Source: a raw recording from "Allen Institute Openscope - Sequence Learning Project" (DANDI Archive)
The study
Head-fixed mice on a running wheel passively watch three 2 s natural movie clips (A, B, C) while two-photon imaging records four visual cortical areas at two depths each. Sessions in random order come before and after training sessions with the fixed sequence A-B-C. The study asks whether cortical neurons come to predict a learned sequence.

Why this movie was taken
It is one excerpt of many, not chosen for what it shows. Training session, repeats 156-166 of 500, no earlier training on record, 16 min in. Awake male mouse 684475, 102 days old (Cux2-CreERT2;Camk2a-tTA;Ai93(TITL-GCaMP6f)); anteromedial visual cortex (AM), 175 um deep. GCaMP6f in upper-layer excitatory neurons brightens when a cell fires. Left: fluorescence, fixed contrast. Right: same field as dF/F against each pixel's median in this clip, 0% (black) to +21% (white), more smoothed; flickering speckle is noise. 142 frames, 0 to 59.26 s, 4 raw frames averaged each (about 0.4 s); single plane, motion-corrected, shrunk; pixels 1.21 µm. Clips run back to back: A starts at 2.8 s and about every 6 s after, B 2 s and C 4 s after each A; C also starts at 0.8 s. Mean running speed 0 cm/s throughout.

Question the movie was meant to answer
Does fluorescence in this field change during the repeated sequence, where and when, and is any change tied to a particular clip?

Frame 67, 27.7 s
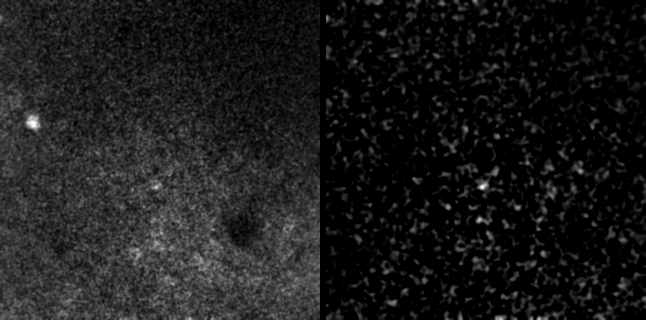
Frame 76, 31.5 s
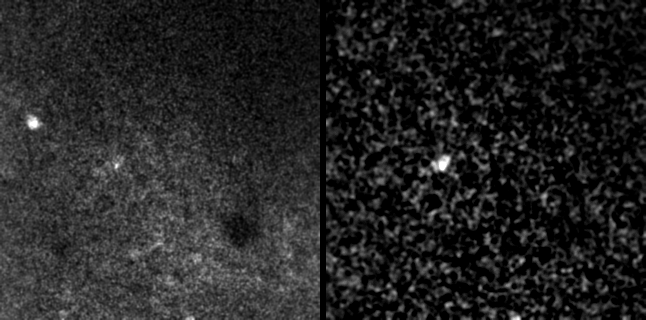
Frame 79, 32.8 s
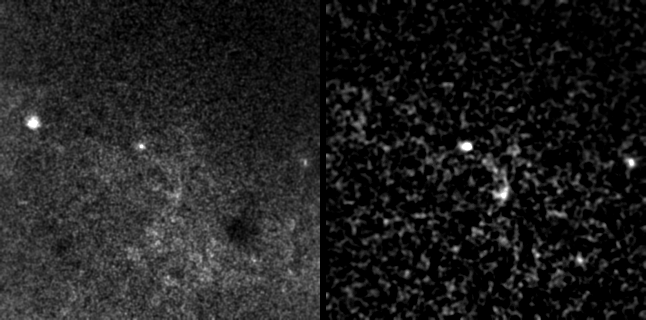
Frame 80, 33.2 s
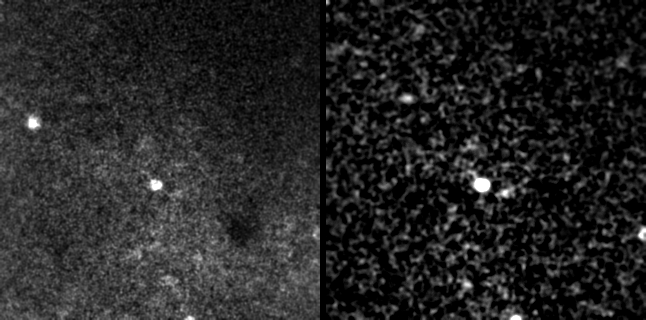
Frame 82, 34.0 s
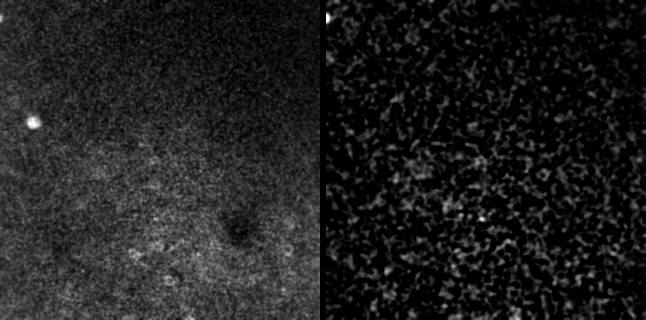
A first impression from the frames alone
Activity passes from late-C sites to an early-A soma across the clip boundary, looking like one boundary ensemble. Seen: at 32.8 s the focus and the right-hand patch are bright and the soma between them is dark. By 33.2 s the soma saturates while the other two shrink. The 57.2 s frame again shows the soma alone after its partners lit first, and 27.7 s shows it outlasting them. At 26.9 and 50.9 s all three share a frame, as 0.4 s averaging would produce. Inference: separate neurons with adjoining preferences (end of C, start of A) are fused by the fixed order into an apparent C-to-A response. The prior-day random-order recording cited in the summary shows that clip content suffices, so this is a good test case for mistaking adjacent tuning for learned prediction.

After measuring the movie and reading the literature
Fixed clip order fuses two separate visual responses
In one mouse's visual cortex two spots brighten around the end of clip C and a nearby cell brightens about 0.3 s later as clip A starts; shuffling the clips the day before training shows that these follow different clips and look like one event only because C is always followed by A.

Are three neighbouring sites in area AM, which light up as clip C gives way to clip A, one ensemble with a learned C-to-A response, or separate responses placed side by side by the fixed order? Raw-rate onsets, all 500 repeats, omission of A, and C followed by grey or B could not be tested here. The evidence is one mouse, one field and three one-minute excerpts.

The observation holds, with limits. At 32.8 s the focus and right patch are bright (10.6 and 5.6 SD) while the soma is at baseline (0.2); a frame later the soma reaches at least 16.1 and the focus drops to 2.2, but the patch barely changes. All three pass threshold in 4 of 10 cycles, the partners alone in 3, the soma alone in none. In 5 of 5 scorable cycles the soma trails by 0.27-0.37 s. Averaging to 0.42 s could produce the frames where all three appear together, but not this consistent order. Motion is at most 0.2 px. This clip does not show that the partners start before C ends.

The decisive comparison is the same field in random order one day earlier, before any recorded training. When C followed C, the patch responded in 2 of 2, the focus in 1 of 2, the soma in 0 of 2. When A followed grey or A, the soma responded in 5 of 6 and the partners in 0 of 6. The partners stayed silent at all 24 boundaries not preceded by C. This survived changes of region size and background correction. So the soma does not need C, and the partners do not need A. On training day 107 the order recurs with a mean lag of 0.31 s in 7 of 7 scorable cycles.

Several results complicate a picture of fully independent cells. On the first training day strengths co-vary (rho about 0.65, p about 0.04 uncorrected), though not significantly on day 107. The focus also fires mid-C, so it is not strictly a late-C site. The soma has occasional small events during B. Shared gain may explain the covariation but its support is weak. Whether the partners signal C's content or its offset rests largely on one event, where the patch rose 0.16 s before C ended. That the focus is a cell is inferred; mechanism is untested.

No publication of this dataset was found. Brief, time-locked, variable-gain movie responses are known in V1 (PMC8397750), and prediction-like activity in naive mice is in print (PMC13496207). What remains is a clear but ordinary instance in AM: order alone makes separate tuning look like a sequence response. The first reader's interpretation is supported for the soma versus its partners; a small learned addition is not excluded.

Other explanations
1. S and F/R as compartments of one cell: about 1%. Partners without S in 2 of 2 C-to-C boundaries; S without partners in 5 of 6 A starts.
2. F and R as one cell: about 5%. Against: on day 101, 3 frames with F above 5 and R below 2 SD, and 5 frames the other way; separate blobs in correlation maps. For: they correlate at zero lag (0.73 main, 0.60 day 107).
3. Learned C-to-A prediction or an F/R-to-S chain as the main cause: about 3%. Each part occurs without the other before training. A small learned addition is untested.
4. Shared gain or arousal on top of tuning, day 102: about 35%. The three-site sum correlates with brightness elsewhere in the field (rho 0.64, p=0.048), but not after subtracting the preceding baseline (0.19) nor with event counts at other sites (0.25). Running 0 cm/s; no pupil data.
5. F/R as C-offset or transition responses rather than C content: about 25%. Not a generic transition response: 0 of 24 boundaries without C before them.
6. Motion, display or averaging artefact: below 2%.

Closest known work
Nearest opened: PMC8397750 (passages opened). Mouse V1 L2/3 responses to repeated natural movies are brief episodes, stable in time and variable in gain across trials and weeks. Same: brief, time-locked, variable-gain responses in upper-layer cells over days. Differs: V1, one continuous clip, no change of clip order. Left as new: only this instance in AM, where reordering clips takes a boundary event apart.

PMC13496207 (passages opened): prediction-like ramping in PM and parietal cortex is present in naive mice with random intervals. Same logic; differs in testing interval timing, not clip identity.

PMC10849505 (passages opened): V1 grating sequences; omission activity after training, but ramping before sequence onset already present at baseline. Differs: gratings, V1, population level.

PMC10619982 (abstract only): neurons tuned to particular movie segments.

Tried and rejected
Motion, duplicated frames and chance timing were tested and rejected; ROI size and annulus choice were varied without changing the F/R-versus-S dissociation. One-cell compartments for S and F/R, and an S response that needs C, were rejected from random order. A first trial-correlation run failed and its contingency table dropped events through missing windows; both were redone. Failing trials were not explained by event counts at other sites (rho 0.25, p=0.49). Day-101 trial correlations (n=4) and amplitude changes across days (depth 175 vs 170 um) were not interpreted.

